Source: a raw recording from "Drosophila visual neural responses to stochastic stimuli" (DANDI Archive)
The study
The authors image neurons of the motion-detection circuit in the optic lobe of living fruit flies by two-photon microscopy while the flies view visual stimuli. They alter ion channel expression in single cell types to ask how the timing of inputs to the direction-selective T4 and T5 cells sets the speed tuning of motion detection.

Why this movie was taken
It is one recording of many, collected to measure visual responses of individual cell types with normal or altered channels; nobody chose it for what it shows. Here a female fly overexpresses the potassium channel slowpoke in Mi1, a medulla neuron that excites T4. Mi1 carries GCaMP6f (brighter when calcium rises; 930 nm excitation). One greyscale fluorescence panel; no structure is labelled. The clip covers 59.69 s (195 frames, about 0.31 s apart, each averaging 4 raw frames) from within a longer session, so faster changes are blurred. Times assume 13 Hz; the series header says 3 Hz, taken to be an error. Which stimulus was shown, and when, is not stored. Frames appear already motion-corrected (black margins and jumps possible); contrast is fixed; bleaching is uncorrected. Stripes or uniform background flicker are probably stray stimulus light. Scale and orientation are unknown.

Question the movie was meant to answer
Does Mi1 calcium fluorescence change during visual stimulation in this genotype, and if so, where and with what time course?

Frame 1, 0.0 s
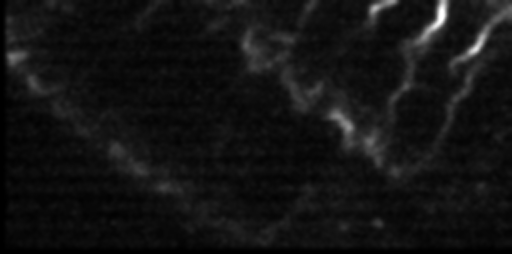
Mi1 neurons repeat column by column across the medulla of the fly's optic lobe. From other work, each sends a neurite through the layers, with arbors mainly in M1, M5 and M9-10. Photoreceptors pass contrast to L1, whose glutamate inhibits Mi1, so a light increment lifts that inhibition and depolarises it. Mi1 then releases acetylcholine onto T4 dendrites in M10, one of several inputs whose relative timing shapes direction selectivity. Slowpoke is a potassium channel opened by depolarisation and calcium; extra copies might hasten repolarisation and shorten Mi1's response, though the effect could be more complex. GCaMP6f will report calcium, not voltage, and with a lag.

At this moment most of the labelled arbor is dim, which fits low calcium, although one frame cannot separate rest from a weak response or low expression. Two roughly parallel, patchy bands are probably arbors in two medulla layers, their clumps perhaps belonging to individual columns; which layers they are is uncertain. The winding processes beside the nearer band, brightest in their thick stretches and continuing as thin strands, could be Mi1 neurites or autofluorescent tracheae. Their brightness alone is not evidence of activity; changes over time may distinguish these possibilities.

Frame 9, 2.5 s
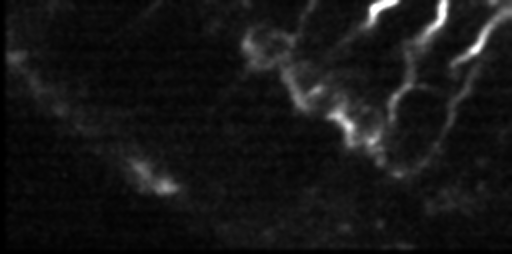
Mi1 calcium probably rises late in this interval, in both arbor layers. The clumps toward the end of the nearer band rise briefly at 0.6 s, sink to a low at 1.8 s and nearly double by 2.5 s, when much of that band brightens with them. In the farther band, a short stretch, perhaps one or a few columns, also roughly doubles between 1.5 and 2.5 s, while its neighbours stay dim or fade. That unevenness argues against a simple field-wide light change, although slight movement in depth could also favour some arbors over others.

Depolarisation opening voltage-gated calcium channels would explain the rise, with local contrast exciting some columns more than others. Faint background striping, probably stray stimulus light, is strongest in the first 0.3 s, just as one end of the farther band dims, so a stimulus may have begun close to the start. Its content is unknown, and slowpoke's effect cannot be judged without a control. One of the three thick processes nearly doubles by 0.6 s and stays bright, while the other two change less. Such a change would be expected of an active Mi1 neurite, but does not by itself exclude a trachea moving into focus.

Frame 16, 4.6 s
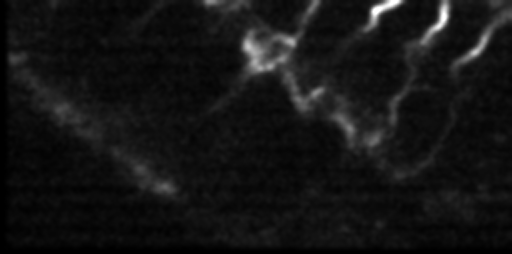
Mi1 calcium probably falls in one group of columns and then rises in another. In the nearer band, the stretch that was bright at 2.5 s fades by 3.1 s, partly recovers at 3.7 s, then fades again by 4.6 s. The neighbouring loop-shaped arbor does the reverse: it is dim until 3.7 s, then brightens steadily through 4.6 s. The neurite joining it and a thin process pointing toward the farther band brighten with it, which suggests the signal spans several compartments of one or a few Mi1 cells. In the farther band the earlier hotspot fades while a more distant stretch rises, though no process can be followed across to pair the two layers.

These opposite changes argue against stray light. Local contrast reaching different columns in turn would explain them, but so would spontaneous activity or slight tilt in depth. The U-shaped strand dims late, again favouring an Mi1 neurite. Fading within about 0.6 s mixes channel closure, calcium clearance and GCaMP6f decay, so it does not reveal slowpoke's effect.

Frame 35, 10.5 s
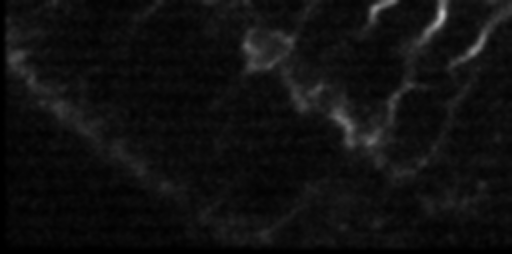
Mi1 calcium probably shifts between groups of columns as the stimulus light stops and then returns. Background striping, probably stray light from the stimulus, is lost by about 4.9 s and is clear again at 10.2 s. When it goes, the distant clumps of the nearer band and the thick process leading to them dim within about 0.6 s, while spots in the farther band and a curved extension beyond its end brighten by 5.5-6.2 s and stay up. When it returns, the clumps and their process flare within one frame, and by 10.5 s the farther spots and extension have faded.

Lost excitation would let calcium fall in the clumps, and other columns could rise through release from surround inhibition or through their own contrast. A movement in depth triggered by the stimulus could also swap arbors in and out of view. The background between the bands does not rise and fall in step, so added stray light cannot explain this.

The loop-shaped arbor follows neither pattern closely: it stays bright through 5.5 s, declines unevenly with a partial recovery at 8.3-8.9 s, and loses about a third of its brightness between 10.2 and 10.5 s. Its joining neurite and the process toward the farther band follow, supporting one signal in connected compartments.

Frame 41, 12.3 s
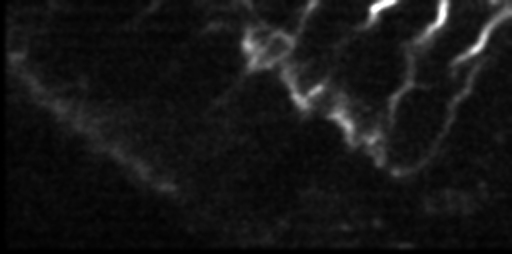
Calcium probably rises in the nearer Mi1 band in staggered steps. The distant clumps rise first, at 10.8-11.1 s, while the loop-shaped arbor stays dim. By 11.4 s the loop and its joining neurite brighten as the clumps fade. The V-shaped arbor between them rises mainly at 12.0-12.3 s, when the clumps recover and the loop stays bright. This order skips the middle columns, so it does not look like one wave moving along the band. Separate local contrast inputs or spontaneous depolarisations fit better.

The thick process continuing toward the clumps brightens and fades with them, while its thick neighbours change less at 10.8 s. That favours an Mi1 neurite over a trachea, at least there. By 12.3 s all three thick processes and the U-shaped strand brighten, so shared drive or a depth shift may add to the final rise. The farther band strengthens modestly around 11.7-12.0 s, then weakens slightly, so the whole field is not rising together. The loop's renewed rise shows that its earlier decline was reversible, not bleaching.

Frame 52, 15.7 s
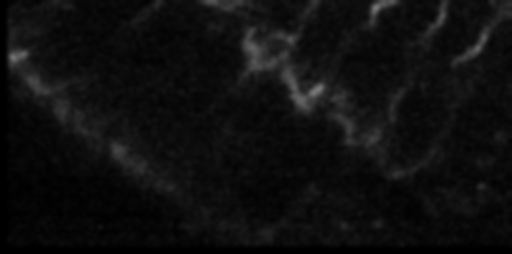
Calcium probably peaks in the V-shaped arbor and distant clumps of the nearer Mi1 band, then falls there as the stimulus light goes off. Both brighten further at 12.9 s and drop by 13.5 s, while the loop-shaped arbor fades more gradually, to a low at 14.5 s. The V and, more weakly, the clumps recover by 14.8 s, so Mi1 cells there probably received renewed drive as the loop's waned. Differing local contrast or spontaneous depolarisation could explain this.

The striping is last clear at 14.8 s and has faded by 15.1-15.4 s. The clumps, thick processes and U-shaped strand then dim together through 15.7 s, while the loop holds and the farther band gathers into brighter spots. This repeats the change seen near 5 s, when the striping also stopped. Less visual excitation, with release or opposite contrast in other columns, would give this pattern; a depth shift triggered by the stimulus change remains possible. The loop's steadiness and the farther band's gain argue against bleaching or uniform light loss. Slowpoke's contribution remains unresolved.

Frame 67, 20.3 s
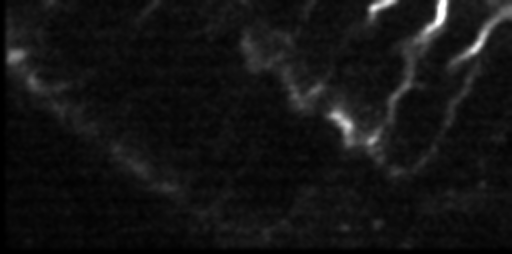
Calcium probably surges in the Mi1 cell or cells forming the nearer band's distant clumps as the stimulus light returns, and spreads through their connected neurite. A weaker, broader rise comes first, without striping: at 16.9-17.2 s the clumps, V-shaped arbor and thick processes brighten, then mostly subside by 19.7 s. Striping reappears at about 20.0 s. Between 19.7 and 20.3 s the clumps roughly double, together with the kinked process leading to them and the middle thick process it continues into, while the loop stays dim and the V rises only modestly. At 10.2 s the same structures had flared as striping returned, so a light-evoked response is now the leading explanation. Depolarisation opening calcium channels throughout one cell fits the continuous path and makes a trachea less likely here.

The other thick processes also brighten, so several cells may share the drive. In the farther band a spot partway along dims while one end stays bright, which argues against stray light but not against stimulus-triggered movement in depth. The decay, needed to consider slowpoke, is not yet visible.

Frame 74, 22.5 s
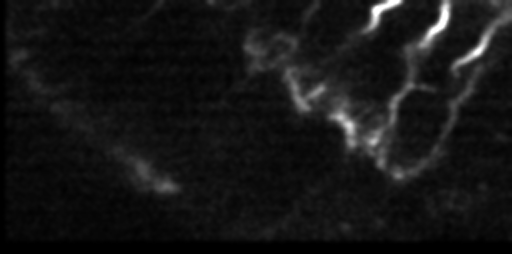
Calcium in the nearer Mi1 band probably stays raised while the stimulus light is on, and more columns join. The distant clumps dip for one frame at 20.6 s, remaining above their level before the light returned, then climb past the first flare by 22.2-22.5 s with the kinked process and thick processes. The V-shaped arbor brightens from 20.9 s, while the loop-shaped arbor stays faint until 21.8 s, peaks briefly at 22.2 s and fades by 22.5 s. Staggered local contrast reaching different columns could produce this order.

In the farther band, the bright spot at one end fades by 21.5 s, whereas a stretch toward the other end brightens at 22.2-22.5 s. Both bands may therefore share the later drive, though no neurite visibly pairs them. The U-shaped strand and a side twig also become clearer, which brighter neurites or a change in depth would each explain. Because the clumps stay high for more than 2 s, this looks like sustained excitation; the one-frame dip cannot be taken as slowpoke-driven repolarisation.

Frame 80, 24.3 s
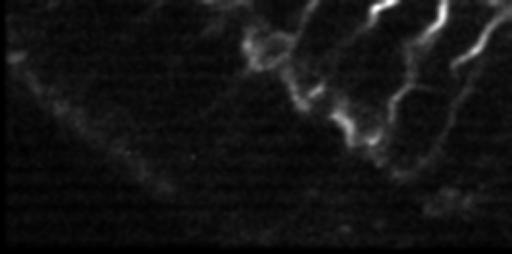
Calcium probably shifts back toward the Mi1 arbor forming the loop, while the opposite end of the farther band quiets. The loop stays faint through 23.4 s, then brightens with its joining neurite at 23.7-24.0 s and falls back partly by 24.3 s. The distant clumps instead fade from 22.8 to 23.7 s, rebound at 24.0 s and fall again at 24.3 s. In the farther band, the late hotspot declines over more than a second, leaving a weak, spread-out signal along the band.

Depolarisation of the loop's cell or cells as drive to other columns wanes would explain this. Striping is still present, so this happens within one period of stimulus light and could reflect contrast reaching columns in turn. A process beyond the loop and a diffuse patch past the U-shaped strand emerge over the same frames, so a change in depth remains possible. The U-shaped strand, V and clumps all fall with the loop at 24.3 s, so that last step is shared and says little about separate column drive. The hotspot's slow fall cannot isolate slowpoke's contribution.

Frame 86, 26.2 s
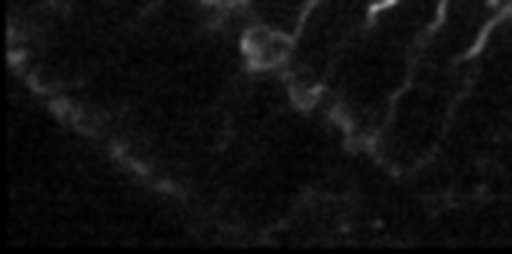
Calcium probably falls in the distant clumps and V-shaped arbor of the nearer Mi1 band as the stimulus light goes off, while part of the farther band rises. Striping is present through 24.9 s and gone from 25.2 s. The clumps and V stay bright through 24.9 s, then lose more than half their signal over about 1.3 s, together with the thick processes, the U-shaped strand and the side twig. The loop declines much less. In the farther band, signal gathers at one end at 24.9-25.2 s and then spreads into separate spots along its length.

The same exchange accompanied the loss of striping near 5 and 15 s, so it probably follows the stimulus. Waning excitation would close calcium channels in the clumps and V; the farther spots may belong to columns released from surround inhibition or given the opposite contrast. Faint strands also appear beyond the farther band's end as the diffuse patch past the U-shaped strand fades, so the brain may instead shift in depth whenever the stimulus changes. A fall shared by so many structures cannot be assigned to slowpoke.

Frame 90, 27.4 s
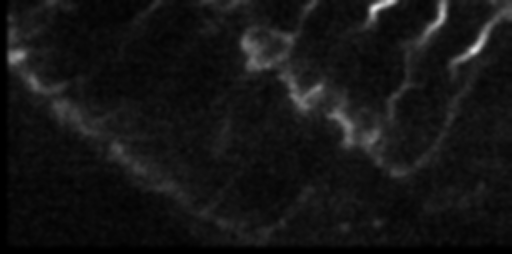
Signal fluctuates together across both Mi1 layers while the stimulus light is off, so this looks like a shared influence and not drive to particular columns. The V-shaped arbor, distant clumps and neurites are dim at 26.5 s, brighten at 26.8 s, drop at 27.1 s and recover by 27.4 s. The loop and one end of the farther band rise and fall in the same frames, and both end higher. The U-shaped strand becomes continuous at 26.8 s and stays traceable through the dip, as does the kinked process leading to the clumps.

Common depolarisation of many Mi1 cells could cause this, but such widespread reversals within about 0.3 s could also come from brief brain movement. Because the two layers change in the same direction, the pattern differs from the exchange seen when striping stops or returns. The rise needs no stimulus change to explain it, since striping stays absent. The one-frame fall therefore gives no measure of slowpoke-driven repolarisation.

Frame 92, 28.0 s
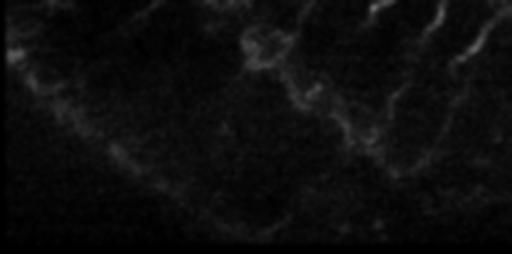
Mi1 calcium may be falling across both arbor bands, but loss of focus or of collected light could explain much of this decline. The V-shaped arbor and distant clumps weaken at 27.7 s and again by 28.0 s, along with the U-shaped strand, while the farther band thins to a few weak spots. If calcium is responsible, waning depolarisation would close calcium channels while pumps clear the ion.

The decline is not uniform. The middle thick process dims strongly by 27.7 s, whereas the one nearest the U-shaped strand holds until then and fades by 28.0 s. The loop loses less than the V and clumps, and a patch beyond it becomes slightly clearer. The kinked process also loses its upper stretch but keeps its lower one, as expected if tissue tilts in depth.

Unlike in several earlier intervals, the farther band does not rise as the nearer one falls, so opposition between them is not a fixed relationship. Slowpoke's contribution remains unresolved.

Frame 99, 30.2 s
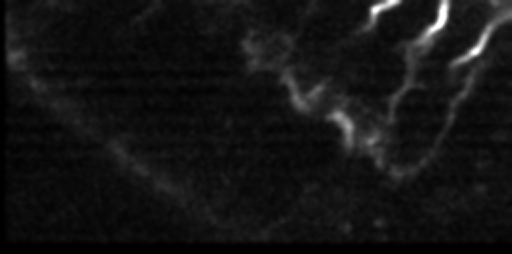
Mi1 calcium may rise twice in the distant clumps, V-shaped arbor and their neurites, but only the second rise comes with stimulus light. At 28.9 s the thick processes, kinked process and U-shaped strand brighten for one frame, along with the loop slightly and one end of the farther band; all are dim again by 29.2-29.5 s. This resembles the shared fluctuations of the preceding seconds, and smeared outlines at 28.6 s suggest that movement contributes.

The flare between 29.8 and 30.2 s is different. Striping becomes clear again by 30.2 s, the clumps, V and neurites rise strongly, and the farther band's spots and extension fade while the loop stays faint. The same pattern accompanied returning striping near 10 and 20 s. Light-evoked depolarisation of the Mi1 cells forming the clumps is therefore likely, although a movement in depth triggered by the stimulus could reproduce it each time. Since the farther band and loop do not gain, added stray light is unlikely to explain it. The fall after 28.9 s was shared too widely to measure slowpoke's effect.

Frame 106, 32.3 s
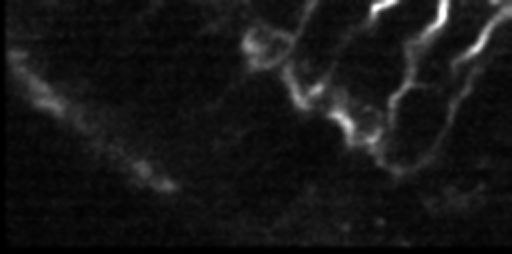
Calcium probably rises in the loop-shaped Mi1 arbor and the farther band after a delay, while the stimulus light stays on. The loop is faintest at 30.5 s; between 30.8 and 31.4 s it sharpens into a ring and its joining neurite reappears, about a second after striping returned. Two stretches of the farther band strengthen over the same frames and more than double by 32.0 s. A diffuse patch past the U-shaped strand emerges and the farther band's faint extension stays lost, so refocusing may contribute.

The distant clumps, already bright, weaken somewhat through 31.7 s and then recover with the V-shaped arbor by 32.3 s, while the loop and farther band stay bright and the kinked process keeps its twig. Local contrast reaching the loop's column later than the clumps' would fit this order, as would slower excitation of those cells. The loop also brightened late after striping returned near 10 and 20 s, which makes a chance fluctuation less likely.

At 32.3 s a faint strand links the V's short arm toward the nearest thick process, favouring an Mi1 neurite over a trachea there.

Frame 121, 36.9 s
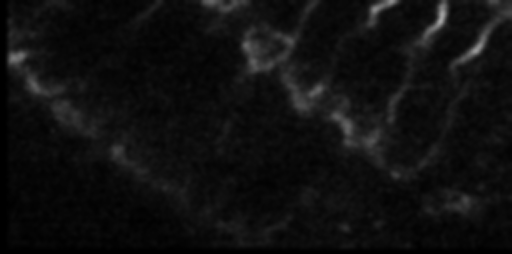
Mi1 calcium probably stays high in the nearer band's clumps until the stimulus light goes off, then falls. The clumps, kinked process and U-shaped strand brighten to 33.8-34.5 s while striping is present. Striping weakens from 34.8-35.1 s, and the clumps lose about half their signal by 35.1 s, with more lost by 36.9 s. The loop holds until 36.0 s and declines later. Spots along the farther band and its curved extension brighten from 35.4 s, as they did when striping stopped near 5, 15 and 25 s.

If the screen darkened, renewed L1 inhibition would hyperpolarise Mi1 and close its calcium channels. Lost stray light alone should not dim the clumps this selectively or brighten the farther spots. Those spots may mark columns with the opposite contrast or released from surround inhibition, but a depth shift tied to the stimulus change could also reveal them. The remaining slow decline outlasts typical GCaMP6f decay, so waning drive or movement, rather than slowpoke-driven repolarisation, may set its pace.

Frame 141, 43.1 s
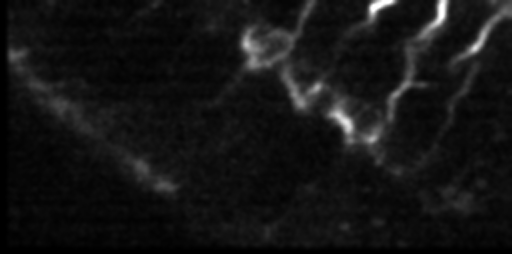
Calcium probably rises across the nearer Mi1 band in steps after the stimulus light returns, reaching the loop last. Everything is low at about 38.2 s, and the clumps and V-shaped arbor partly recover by 39.1 s. Striping returns at about 40.0 s. By 40.9 s the loop and V are faint while one clump is bright, and the farther band loses its spots and curved extension, as it did each time striping came back. The V, clumps and thick processes strengthen through 41.8-42.2 s. At 43.1 s the loop and its joining neurite nearly double within one frame and a stretch of the farther band brightens.

The loop's rise comes about 3 s after the light, whereas the clumps begin within about 1 s. It also lagged the clumps after earlier light returns. Relief from L1 inhibition could excite Mi1, with contrast reaching the loop's column later or with slower recruitment of that cell. Depolarisation fits this last step better than refocusing alone, because the clumps and kinked process stay bright as the loop rises. The lag varies between repeats, so it gives no fixed response time, and slowpoke's contribution remains unresolved.

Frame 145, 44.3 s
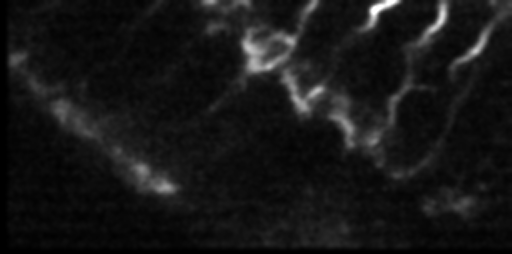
Mi1 calcium probably keeps rising in the loop-shaped arbor and farther band while it begins to fall in the nearer band's clumps. The brightest clump fades by 43.4 s, partly recovers at 43.7 s and is dimmer still by 44.3 s. The loop changes little until 44.0 s, then brightens further with the process pointing from it toward the farther band. The farther band's hotspot strengthens from 43.1 s onward, and its signal ends abruptly beyond that hotspot.

Striping is still present, and the farther band's curved extension, which appears whenever striping is absent, has not returned. This is therefore not the exchange that accompanied losses of light near 15 and 35 s. An arbor emerging beyond the loop and the weaker upper stretch of the kinked process still leave room for some refocusing. The V-shaped arbor stays fairly steady, so uniform light loss is unlikely to explain the clumps' decline. Depolarisation of the loop's Mi1 cell or cells, with matching output-layer activity, would explain two layers rising together, though no neurite can be followed between them.

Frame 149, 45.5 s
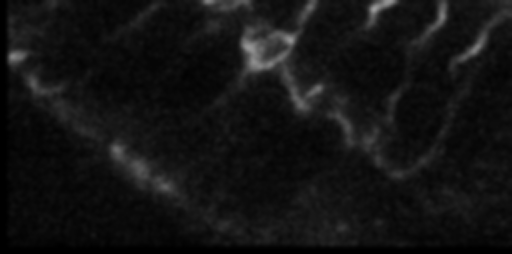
Mi1 calcium probably falls in the V-shaped arbor and distant clumps as the stimulus light goes off, and later in the loop. The clumps are already fading at 44.6 s; they and the V dim sharply by 44.9 s and reach a low at 45.2-45.5 s, with the thick processes and kinked process. The loop loses only about a fifth, and the U-shaped strand stays visible, so uniform light loss fits poorly.

In the farther band, the end hotspot fades after 44.9 s, while a spot and curved strand at the opposite end and a faint extension emerge and the diffuse patch past the U-shaped strand weakens. Striping is gone by 45.2 s. This is the same exchange that followed striping loss near 5, 15, 25 and 35 s, so it is probably locked to the stimulus.

A darker screen restoring L1 inhibition of Mi1 could explain the fall in the clumps and hotspot. The farther spots that rise would then need opposite contrast, release from inhibition, or a stimulus-triggered shift in depth. Because activity and movement are not separated, slowpoke's influence cannot be isolated.

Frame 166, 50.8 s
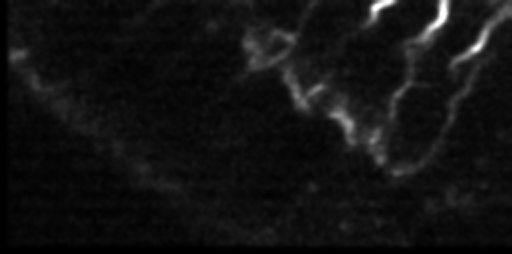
Mi1 neurites probably bridge the two arbor layers here. Between 46.5 and 49.8 s, while the stimulus light is off, thin strands leave the loop and the far end of the farther band and enter the gap between the bands. This is the closest the movie has come to showing the columnar link expected of Mi1, though neither strand can be followed all the way across. They could be visible because calcium is high in those cells or because the plane has shifted.

Calcium may dip in the V-shaped arbor and clumps, which fade with the thick processes at 48.0-48.3 s while the loop stays bright, then recover partly by 49.8 s. Striping returns at 50.2 s, and in that same frame the farther band's spots and extension drop sharply. By 50.8 s the V, clumps, thick processes and kinked process, with its twig, are strong, whereas the loop and its joining neurite have dimmed.

Light onset probably excites some Mi1 cells while the signal in others falls, as it did near 10, 20, 30 and 40 s. Opposing contrast or surround inhibition could divide the columns in this way, as could movement triggered by the stimulus, so slowpoke's effect is unresolved.

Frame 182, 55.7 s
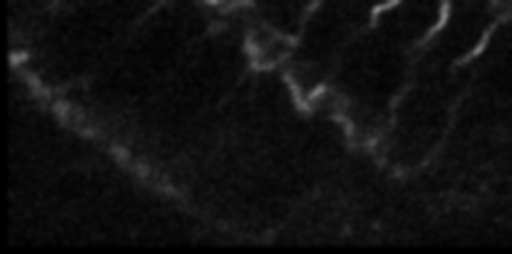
Mi1 calcium probably stays raised in the V-shaped arbor while the stimulus light is on, then falls as the light goes off. After a general dip at 51.7 s the V and thick processes recover and remain fairly bright through 54.5 s, although the loop and farther band stay weak and the clumps respond less than in earlier lit periods. At 54.8 s the V, clumps, loop and farther band all brighten, the V for a single frame and the loop and farther hotspot for about a second. Depolarised Mi1 cells could raise calcium in both layers, but the thick processes brighten too, so a brief movement remains possible.

Striping fades from 55.1 s. By 55.7 s the V, clumps and thick processes dim and an arbor emerges beyond the loop, while the farther band stays bright. Striping has now stopped near 5, 15, 25, 35, 45 and 55 s and returned midway between, so the stimulus light appears to be on for about 5 s and off for about 5 s. The opposed changes in the two bands follow that cycle, through visual drive to Mi1, stimulus-evoked fly movement, or both. Slowpoke's effect remains inseparable.

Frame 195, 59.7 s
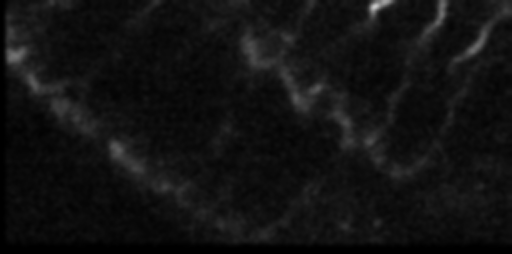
Mi1 calcium shows no sustained rise over this last stretch, which fits the stimulus light being off. The V-shaped arbor and thick processes are brighter at 56.3-56.6, 57.2-57.8 and 58.8-59.1 s and dimmer at 56.9, 58.2-58.5 and 59.4-59.7 s. At 56.9 s the loop and farther band dim in the same frame; in the later swings the farther band follows the V only partly and the loop changes little. The swings are therefore not a simple exchange between the two bands.

Shared rhythmic depolarisation of Mi1 cells or brief brain movement could produce such quick changes, and this movie cannot separate them. The farther band's spots and extension stay visible throughout, as in earlier periods without striping, and a faint strand appears between the layers, so the overall view remains that of a light-off period.

By 59.7 s the V and loop are both dimmer than at 55.7 s, while a hotspot partway along the farther band is brighter, so bleaching alone fits poorly. No stimulus change falls within these seconds, and without a control slowpoke's effect cannot be established.

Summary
Mi1 neurons carry contrast signals through medulla columns. From other work, a light increment relieves L1's glutamatergic inhibition, so Mi1 calcium rises in M1, M5 and M9/10 [PMC6845231] and T4 is excited. GCaMP6f follows with a lag, and extra slowpoke might hasten repolarisation.

Here two patchy bands, probably Mi1 arbors in two layers, follow a cycle of about 10 s. Faint striping, probably stray stimulus light, is present for about 5 s and absent for about 5 s, six times, returning near 10, 20, 30, 40 and 50 s. While it is present, the distant clumps, the V-shaped arbor and their neurites are brighter; the clumps average about 1.6 times their unlit level. Spots at one end and partway along the farther band, with its extension, do the opposite. The loop usually rises late in the lit period and declines after it. On top of this, both bands often fluctuate together within about 0.3 s. Small steady spots outside the bands barely take part, so uniform light loss fits poorly, while movement remains possible. There is no lasting trend, and reversible dimming argues against bleaching as the main cause.

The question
This movie answers the question in part. Mi1 fluorescence probably does change with visual stimulation: six cycles agree in phase, and a 10 s rhythm this strong is not expected from random drift of the same smoothness. The clumps and their neurites usually begin to rise within about 1 s of striping returning and fall over about 0.3-1.5 s once it stops. The V tends to peak near the end of the lit period, and the loop usually lags the clumps by one to several seconds. In the farther band, one stretch also tends to rise partway through the lit period (2.5, 22.5, 32 and 44.3 s).

Two cautions remain. Striping is only an indirect record of the stimulus, whose content is unknown. Depth movement triggered by the stimulus could mimic the exchange between bands; the in-plane motion correction does not follow the 10 s cycle, but depth was not measured. In recordings of another slowpoke fly and a slowpoke-RNAi fly, both bands rise together with striping on the same cycle, which supports a visual response. Two further flies show it weakly or not at all. With no unmanipulated control, no effect of slowpoke can be given.

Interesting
First, stretches of the farther band dim when stimulus light comes on, although Mi1 is an ON cell. These columns may see the opposite contrast or receive surround inhibition, or may leave focus. Confidence that this follows the stimulus is high; confidence that it is calcium is low to moderate. A calcium-insensitive red marker, volume imaging and receptive-field mapping would decide.

Second, the clumps, V and loop tend to respond in that order, with sharp borders between arbors. A stimulus moving across columns or differing excitation could cause this. Confidence is moderate for the order and low for the cause, because lags vary between repeats. Stimulus logs and repeated single-column flashes would test it.

Third, the thick processes are probably Mi1 neurites. The kinked process tracks the clumps closely, and the loop's neurite and the process toward the farther band track the loop, as expected of columnar cells; other flies with Mi1 labelled show similar winding processes joining arbors. Confidence is moderate, since tracheae are not strictly excluded. A membrane marker in Mi1 and flies without GCaMP would settle it.

